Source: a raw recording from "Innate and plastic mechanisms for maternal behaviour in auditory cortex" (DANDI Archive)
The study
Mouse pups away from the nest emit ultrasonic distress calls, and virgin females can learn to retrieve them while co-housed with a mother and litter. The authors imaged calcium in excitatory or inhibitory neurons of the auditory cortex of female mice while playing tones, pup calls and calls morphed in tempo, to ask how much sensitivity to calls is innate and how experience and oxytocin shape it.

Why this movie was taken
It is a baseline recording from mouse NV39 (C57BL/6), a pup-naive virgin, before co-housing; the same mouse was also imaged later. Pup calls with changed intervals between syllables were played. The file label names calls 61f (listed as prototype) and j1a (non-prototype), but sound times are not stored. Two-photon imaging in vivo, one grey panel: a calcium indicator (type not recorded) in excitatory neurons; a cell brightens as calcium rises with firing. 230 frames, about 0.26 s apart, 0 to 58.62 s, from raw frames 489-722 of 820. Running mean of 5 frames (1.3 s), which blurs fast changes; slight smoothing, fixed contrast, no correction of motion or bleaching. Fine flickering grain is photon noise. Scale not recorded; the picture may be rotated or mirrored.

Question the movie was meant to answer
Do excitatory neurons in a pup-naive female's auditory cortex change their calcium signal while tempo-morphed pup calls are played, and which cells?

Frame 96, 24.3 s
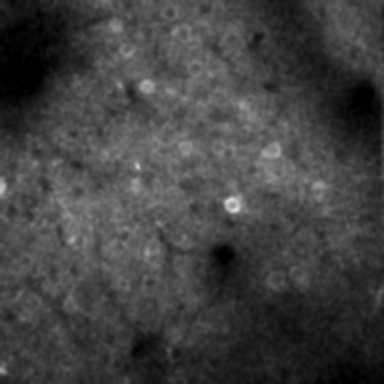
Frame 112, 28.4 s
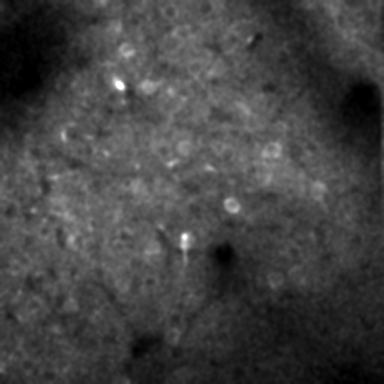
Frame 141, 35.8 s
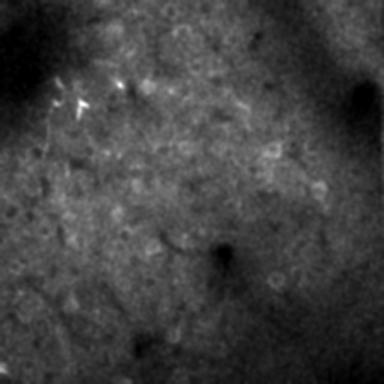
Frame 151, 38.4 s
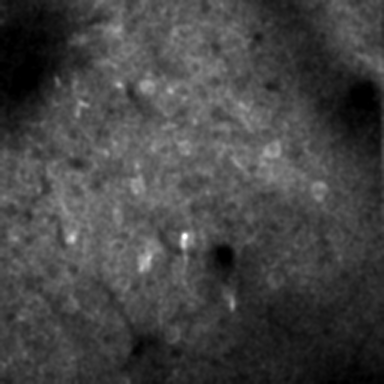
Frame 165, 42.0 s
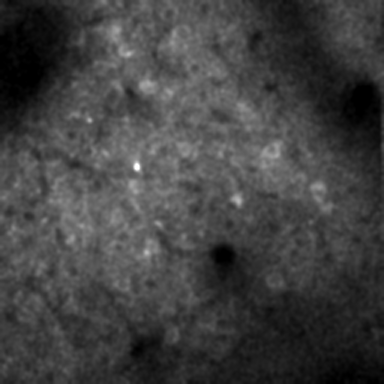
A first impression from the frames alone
One soma recurs about every ten seconds, and a distant compact neurite joins three of its four bouts. Seen: the round soma's neighbour is visible as a brighter ring near 21.8, 31-31.7, 41.7-43.5 (weakly) and 50.2-51.7 s. The compact neurite is bright at 21.8, 41.7-42.0 and 50.2-50.4 s, but not at 31.7 s. It also flashes at 10.0 s. Other sites repeat after about ten seconds at other phases: compact body 28/38 s, V-shaped segment 35/45 s. Inference: a repeating stimulus, a slow intrinsic rhythm, or a shared arbor could produce this. It qualifies my summary's 'no clear regular rhythm', which may hold for the population but not for single cells. Four cycles, differing phases and movement before the last one limit confidence.

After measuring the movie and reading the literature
Four ten-second-spaced bouts do not prove a rhythm
A nerve cell in a mouse's hearing cortex brightened four times about ten seconds apart and a distant bright process joined three of those times, but the same cell also had weaker off-beat rises, and one minute of recording cannot tell a rhythm or a repeated sound from chance.

Whether these bouts follow a sound cannot be tested: sound times are not stored and only 230 of 820 frames are available. What can be tested is whether they are real, and whether four cycles are enough to call a rhythm.

They are real. A crescent-shaped cell near the upper-left vessel brightens at 22.0, 31.5, 42.5 and 52.0 s, and a compact process some 115 pixels away brightens with it in three of those four bouts, missing 31.5 s. The bouts survive without registration, the adjacent round cell is flat at 31, 42 and 52 s, and the brain moves only at 46-50 s. The five-frame average blurs 1.3 s, so it cannot create gaps of ten seconds, though it shifts onsets slightly. The process is clipped in 42 of 230 frames. Excerpting matters more: a minute chosen from a longer file holds only four cycles.

The rhythm is not established. The same cell has weaker peaks at 5.6 and 9.7 s and rises near 2.5 and 46 s, so the regular series is four of six or eight events. With all eight, the timing is as irregular as chance (CV 0.50, p 0.59; the four alone 0.07, p 0.013). A cell with six to eight random events contains such a regular run 5-22% of the time. The autocorrelation peak (0.17) is matched by 36% of random traces.

A replayed sound remains possible. Recordings last multiples of 20 frames, which would suit a 40-frame, 10.24 s trial (inference). Under a control that keeps cells' synchrony, one of five other movies clusters clearly at that period, the same-mouse baseline only marginally, three not, nor does the main population (p 0.62). Five of six soma onsets fall near one phase, but all six do not pass, and the result depends on the onset threshold; the process never passes with all its onsets.

A shared arbor is unlikely: 6.9% of distant pairs correlate as strongly, and no connecting process appears. A private slow rhythm is not excluded, but published slow single-cell rhythms are far slower.

I rate chance regularity about 60% and partial sound-locking about 30%. Responses to replayed calls in auditory cortex are known. The source paper could not be opened; its trial interval, with all 820 frames, would decide. Nothing new is established.

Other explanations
Partial locking to a repeated sound, about 30%. For: file lengths are multiples of 20 frames, which suits 40-frame trials (inference); one other movie clearly clusters at that period and a same-mouse one marginally; five of six soma onsets fall at frames 3-11 of 40 (p 0.013; agreement with the same-mouse phase p 0.02) and four of six neurite onsets at 4-12 (p 0.04; 0.055). Against: those subsets were chosen after looking. With all six onsets the soma gives p 0.16 (outside phase 0.07) and the neurite 0.50 (0.27); free choice of period gives p 0.21-0.86. The result moves with the onset threshold: soma R p 0.03, 0.15, 0.15, 0.13 and phase p 0.016, 0.06, 0.24, 0.79 for 30, 50, 70% rise and peak; the neurite is never significant. The same-mouse phase itself rests on 15980979 (marginal) and 15980987 (no locking, p 0.55). | Intrinsic slow or arousal rhythm, about 6%. For: field brightness has a 9.4 s component and correlates with soma (0.36) and neurite (0.50). Against: the neighbouring soma does not follow. | Shared arbor, about 2%. For: r 0.49, above all 210 circular shifts (maximum 0.37), and four joint onsets, p 0.014. Against: silent at the 31.5 s bout, fires alone near 54.5 s; 213 of 3,089 distant ROI pairs (6.9%) correlate as strongly; no connecting process in the correlation maps, and a short stretch at (128,117) follows the neurite (0.68), hardly the soma (0.32). | Focus, motion or averaging, about 2% for the four bouts: checks.

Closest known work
Nearest opened: PMC11538960, two-photon imaging of layer 2/3 mouse auditory cortex with vocalisations replayed every 5 s, ten repeats each, single-trial traces, citing Schiavo 2020 for its response test. Same: per-cell events under repeated calls. Differs: pups of P12-21, adult male syllables, known sound times. PMC10781645 (opened): ultraslow periodic single-cell calcium activity in entorhinal and visual cortex. Same: slow single-cell autocorrelation peaks. Differs: example periods of about 60-150 s, far longer records, no sound. PMC8387235 and PMC13321355 (passages read): related maternal-call work; the passages returned gave no trial timing. PMC8853659 (abstract only): arousal and cortical population activity. Left as new: nothing established.

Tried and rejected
Sound-locking across movies: looked present in 4 of 5 with cells shuffled independently, but a control keeping their synchrony left one clear and one marginal. Same-mouse phase carried to the main movie: significant only for chosen subsets or the earliest onset threshold. Main-movie population rhythm: absent (p 0.27; p 0.62). An 80-frame fit (p 0.028) dropped: one of several periods tried, fewer than three cycles. Synchronous peaks in other movies: 6 of 9 fall at times of above-median motion. Shared arbor: no connecting process. Focus or registration artefact: bouts persist unregistered and the neighbour is flat. The first registration script failed on a library argument and was redone.

